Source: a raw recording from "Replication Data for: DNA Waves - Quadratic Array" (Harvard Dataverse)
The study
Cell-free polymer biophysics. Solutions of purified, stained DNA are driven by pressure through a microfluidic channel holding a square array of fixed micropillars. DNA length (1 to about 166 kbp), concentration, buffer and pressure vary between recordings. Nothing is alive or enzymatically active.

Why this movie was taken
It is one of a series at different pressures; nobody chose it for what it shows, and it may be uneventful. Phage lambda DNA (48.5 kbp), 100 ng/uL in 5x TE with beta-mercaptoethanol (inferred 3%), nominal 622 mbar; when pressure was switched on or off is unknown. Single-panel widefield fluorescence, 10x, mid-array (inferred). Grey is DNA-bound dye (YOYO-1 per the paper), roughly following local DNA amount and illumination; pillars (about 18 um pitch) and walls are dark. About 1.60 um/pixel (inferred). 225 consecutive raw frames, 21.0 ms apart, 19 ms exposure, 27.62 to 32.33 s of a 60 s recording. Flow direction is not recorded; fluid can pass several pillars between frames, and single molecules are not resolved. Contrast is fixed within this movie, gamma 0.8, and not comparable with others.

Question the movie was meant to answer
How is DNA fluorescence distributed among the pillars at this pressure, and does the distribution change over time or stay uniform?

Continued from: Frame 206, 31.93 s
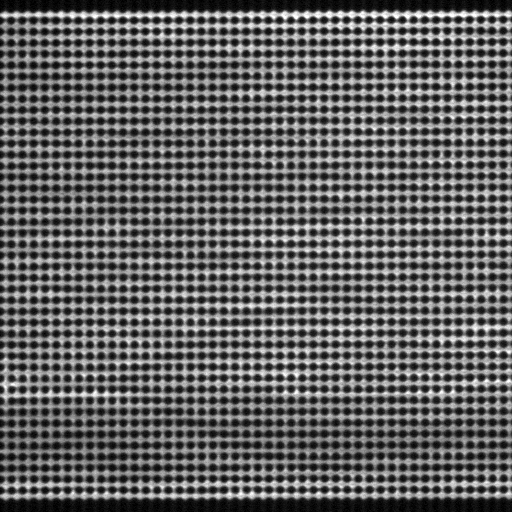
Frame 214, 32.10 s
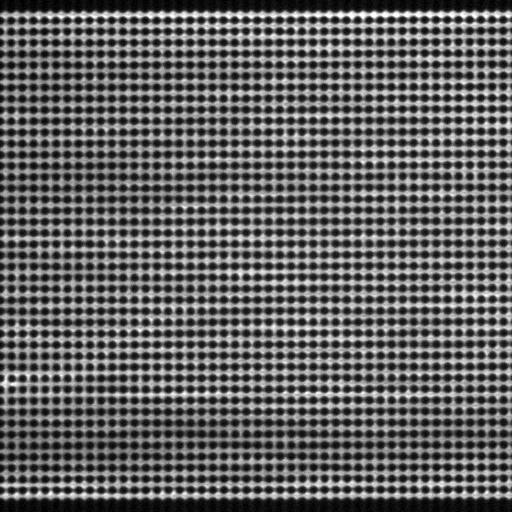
The inner wake discharges. Its arms are still loaded at 31.97 s, mainly the upper one, but by about 32.07 s the inner gaps of both are back near the surrounding level, and in the nearest upper rows the filled zone that had persisted since about 31.2 s is lost within a few frames. Only the outer end of the lower arm still holds DNA. As before, the loss is faster than the loading, which suits a line of sheltered gaps being washed out.

The lane along the site's lower side is fed at the same time. Its 11-pillar streak at 31.93 s has been swept on, the lane is fainter just afterward, and DNA-rich stretches run along it again from about 32.04 s, covering roughly 9–21 and 26–39 pillars in by 32.10 s. Successive pulses washed downstream from the site and its wake would leave such gaps, though parcels of rich supply could as well.

The left-edge core stays beside the first pillar, with about six filled gaps above it and three to six below. Elsewhere DNA stays broadly even, with weak, short-lived streaks and slow upstream ripples in the gaps.

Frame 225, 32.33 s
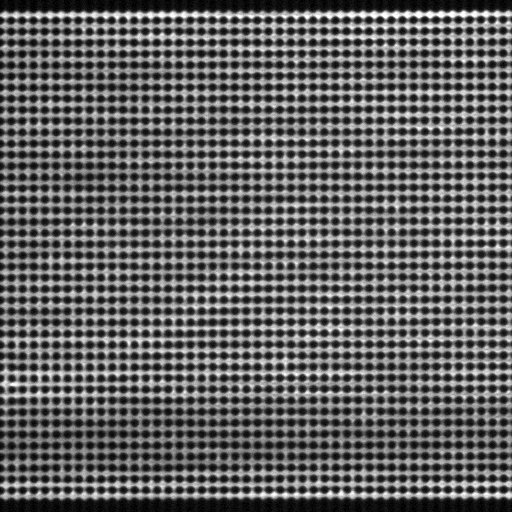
The left-edge site ends the recording still full on one side. DNA fills about seven gaps above the core from 32.18 s and eight at 32.33 s, while the row below thins to about two by 32.29 s before partly recovering. Bright DNA runs as a streak along the lane above the site for roughly ten pillars around 32.29 s, then weakens, but the gaps beside it keep their DNA. A core lasting about 4.7 s still fits an entangled clump sheltering slow fluid behind it.

The wake begins to reload. The inner upper arm, near the surrounding level at 32.18 s, is brighter again by 32.28 s in the same lanes as before, so the pattern rebuilds where it was lost.

The lane on the site's lower side loses its long enrichment after 32.10 s, but DNA-rich stretches lie about 26–34 pillars in by 32.33 s, with another at 24–31 in the lane above. Both are downstream of the site, as intermittent shedding would place them. Elsewhere, lane streaks are swept along at about 6 mm/s and the gaps carry slow upstream ripples, while the broad distribution remains even. Fluorescence alone cannot show whether elastic stress drives these patterns.

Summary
Pressure drives lambda DNA, close to its overlap concentration, between fixed pillars, where coils are stretched again long before they can relax. The solution flows away from the left edge: the lane pattern shifts about 7 pillars per frame throughout, roughly 6 mm/s at the inferred scale. The fluid crosses over six pillars during one exposure, so much of the length of most lane streaks is motion smear.

The gaps between successive pillars of a row are a second, slower compartment. They hold DNA for several frames, and filled gaps form ripples about 5–6 pillars (100 µm) long that drift upstream at about 20 pillars per second, linked weakly to neighbouring rows. In similar arrays at higher concentration, such gaps hold vortices that accumulate and shed DNA [PMC10893274].

DNA stays lodged beside the first pillars at the left edge for all 4.7 s, mostly filling five to eight gaps behind it. From there a V-shaped wake of DNA-filled gaps opens downstream, about 20 pillars long. Its arms load unevenly and empty: the upper arm discharges near 28.4, 29.9 and 32.05 s. Losses from the site are followed about 40 ms later by enrichment in the bordering lanes downstream, as shedding would give.

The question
Broadly, DNA is evenly spread along the array at this pressure, with a dim band near the lower wall and bright wall lanes; this layout is almost identical at 27.62, 29.93 and 32.33 s. Locally the distribution is neither uniform nor constant. Lane streaks are swept through within a few frames, upstream ripples run along rows across the array with steady strength, and the wake fills and empties (28.19, 28.50, 31.63 and 32.07 s). No coherent wave spans many rows apart from the V. In recordings of the same series, 41 mbar shows no ripples, 422 mbar shows them mainly in the lower half, and 1500 mbar shows stronger, faster ones. Pressure onset and the rest of the 60 s are not seen, and steady brightness differences may partly reflect illumination or geometry.

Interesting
First, the ripples travel against the flow. Probably a filling gap changes the flow into the gap upstream, but the mechanism is not visible. I am confident of the direction. Faster, higher-magnification imaging with tracer beads would show whether gap vortices collapse in sequence.

Second, one lodged site casts a V-shaped wake across many lanes. An entangled clump is likely: the fields at 41 and 422 mbar show no such site there, while 1500 mbar shows a comparable bright spot elsewhere. I am confident of the wake, less so of elastic coupling between lanes. Placing a deliberate obstruction, and comparing shorter DNA, would test it.

Third, lanes beside the wake carry two to three times as many strong streaks as lanes in the upper half. Shedding is the better explanation than uneven supply, with moderate confidence, because the streaks follow DNA loss from the site. Imaging upstream of the site would separate them.

